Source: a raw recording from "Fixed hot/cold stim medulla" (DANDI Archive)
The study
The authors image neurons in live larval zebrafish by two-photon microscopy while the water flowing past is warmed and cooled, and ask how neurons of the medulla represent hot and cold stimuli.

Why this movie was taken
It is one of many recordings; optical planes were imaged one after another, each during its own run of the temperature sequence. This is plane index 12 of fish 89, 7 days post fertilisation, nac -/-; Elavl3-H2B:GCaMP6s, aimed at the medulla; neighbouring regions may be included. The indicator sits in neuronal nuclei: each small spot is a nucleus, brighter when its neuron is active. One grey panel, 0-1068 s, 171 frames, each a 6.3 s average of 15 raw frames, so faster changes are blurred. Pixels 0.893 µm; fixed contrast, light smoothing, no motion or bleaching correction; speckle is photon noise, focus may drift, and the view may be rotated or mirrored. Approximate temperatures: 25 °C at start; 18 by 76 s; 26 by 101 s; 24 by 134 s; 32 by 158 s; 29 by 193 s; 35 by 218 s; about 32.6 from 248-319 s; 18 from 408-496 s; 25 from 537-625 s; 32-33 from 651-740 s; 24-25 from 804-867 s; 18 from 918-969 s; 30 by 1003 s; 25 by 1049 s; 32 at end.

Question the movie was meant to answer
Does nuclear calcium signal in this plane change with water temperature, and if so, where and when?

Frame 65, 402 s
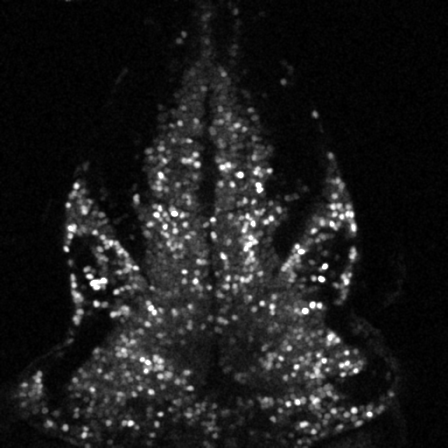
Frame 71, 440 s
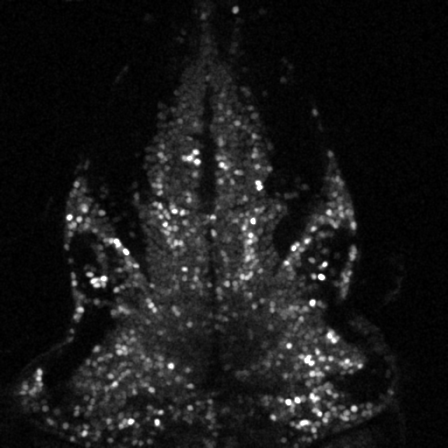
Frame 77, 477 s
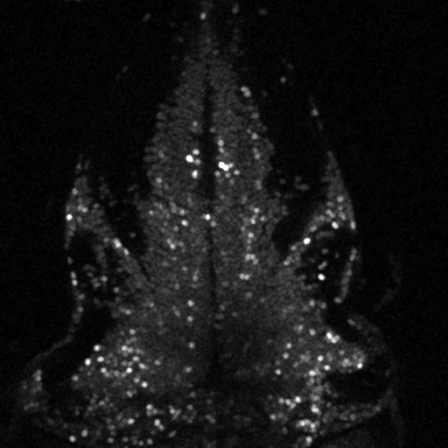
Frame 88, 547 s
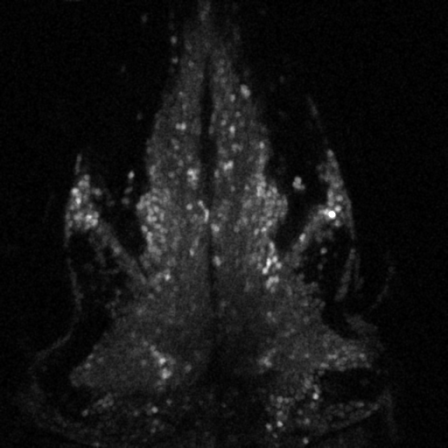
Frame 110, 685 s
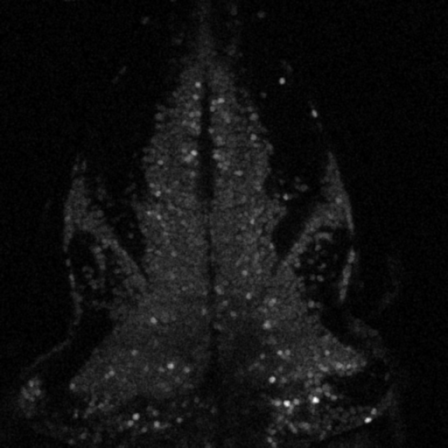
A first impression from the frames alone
A small non-adapting cluster follows absolute cold while neighbouring columns adapt. The cluster stays bright through steady 18 °C at 477-484 s while the columns fade. It is still bright at 515 s, intermediate at 578-609 s (25 °C), dim by 660-697 s in heat, and regains signal at 823-880 s as the water cools. A graded level that holds through steady temperature, beside strongly adapting neighbours, suggests a tonic thermometer-like signal next to a cold-change signal. Cell identity is unknown. A slow internal state that follows temperature, or temperature-dependent indicator brightness, are alternatives, although neighbouring nuclei do not share the time course.

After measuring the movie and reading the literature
Some hindbrain cold cells hold their signal
In the hindbrain of one young zebrafish, 8 of 12 measured nerve cells beside the midline kept or raised their signal through about 90 seconds of steady cold while most neighbours faded, but only two of them, and one in the next plane, looked like rough thermometers.

Several decisive tests could not be run: there is no z-correction, no unclipped data, no inert nuclear label, no behaviour and no cold hold beyond about 90 s. Within those limits, part of the first reader's observation stands.

When water is held at 18 C, most cold-activated nuclei fade. Beside the caudal midline, 8 of 12 nuclei with signal keep at least 80% of their early level, against 3 of 80 in the columns and 71 of 468 overall. The difference recurs in the third hold and, weakly, in the adjacent plane of the same fish (4 of 10). The window was picked because of the effect, so p values are optimistic. Only four of the eight (27, 49, 55, 652) are clearly sustained in both holds; two others prefer intermediate cool after cold, and two are weak late risers. Four of twelve decay like the columns. The cluster is thus a mixture, and sustained nuclei are commoner elsewhere: they occur in all five other movies, while the cluster itself was found in one of five.

A rough thermometer reading survives for 49 and 55, and for nucleus 22 in plane 11. Temperature explains about 80% of their variance, and 49 and 55 have similar levels on three visits to about 25 C. Against this, both are clipped in late cold, though their rims do not decline; both are low at 546-597 s in steady 25.4 C water; and two other bright nuclei in plane 11 differ strongly between visits.

Image formation matters. Each frame averages 15 raw frames, which cannot create a 90 s plateau, but fixed contrast clips the brightest nuclei and a single uncorrected plane drifts. Inactive texture shows the plane displaced at 546-597 s, exactly when 49 and 55 dip; it also changes between early and late cold hold (correlation 0.66), and two weak risers track the shift. Focus is unlikely to explain nuclei bright at both ends while neighbours fade, but it contributes elsewhere. Warming-evoked suppression, a slow state, and adaptation slower than 90 s remain open. Calling the columns a cold-change signal is also not supported: their mean follows cold below 25 C better than cooling rate.

No source paper was found. The nearest work opened, MINE, already describes zebrafish hind- and midbrain neurons excited by colder temperature without a derivative component, under laser heating at 22-30 C. Flies have non-adapting cold thermometer cells. What remains is a location and an 18 C hold, in one fish: a modest new case of a known kind.

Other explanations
1) Focus drift. Real (up to 4.7 px in y; plane change at 546-597 s) and present within both holds (texture 0.66). Neighbouring columns fade in the same plane and 49/55 are bright at both ends, so as sole cause of retention 0.1; as a contributor in weak late risers (323, 652) 0.4; as contributor to the post-warming dip 0.7.
2) Warming-evoked suppression with slow rebound. 49 and 55 dip and recover together; in four planes of fish 89, 30-39% of sustained nuclei rise in the 25 C hold vs 1-4% of adapting nuclei, but in fish 85 it is 50% vs 28%, and dark adapting nuclei are a poor focus control. 0.3 as a contributor.
3) Temperature-dependent indicator brightness. Neighbours in the same water fade. 0.05 as sole cause; no inert label to test it.
4) Arousal or motor state following cold. Untested. 0.15.
5) Adaptation slower than 90 s. Untested; slopes in 27, 14 and 45 favour it for those cells. 0.4.
6) Display clipping hiding decay in 49/55. Rims argue against it, unclipped raw data not available. 0.15.

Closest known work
Nearest: PMC10310322 (MINE, eLife 2023; passages opened). Same: larval zebrafish, nuclear GCaMP6s, two-photon; receptive-field cluster 12 is excited by colder temperatures with no zero crossing, read as absolute temperature, predominantly in hind- and midbrain; linear neurons enriched in posterior and medial hindbrain; derivative cells also described. Differs: laser heating, random waves of 22-30 C, no steady 18 C hold, no paramedian medullary cluster in the passages read. Left as new: only the location and the 18 C hold, in one fish.
PMC10624821 (Drosophila ON responses, Nat Commun 2023; passages opened). Same idea: non-adapting 'thermometer' projection neurons (TPN-II) in the cold range, beside adapting ones. Differs: fly.
PMC12151342 (PLoS Comput Biol 2025; passages opened). Same line family, behaviour and model predictions, no neural recording; does not report this in the passages read.
PMC6078808: tried, not in the open collection, not read.

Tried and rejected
- One homogeneous cluster: rejected; 4 of 12 decay, 2 peak at intermediate cool.
- Cluster unique in being sustained: rejected; 71 of 468 nuclei, 42 of them in the rostral field, and all 5 other movies.
- Clipping as sole cause: unlikely from rims and unclipped nuclei, not excluded.
- Dip at 546-597 s as proof against an absolute code: withdrawn, the plane was displaced.
- Columns as a cooling-rate signal: not supported; mean fits cold below 25 C (R2 0.65) and not cooling rate (0.05).
- 'Bright at 25 C only after cold' as a cluster speciality: rejected; 6 nuclei in the plane, and 27 show the reverse.
- Same cluster in fish 73: scattered sustained nuclei only.

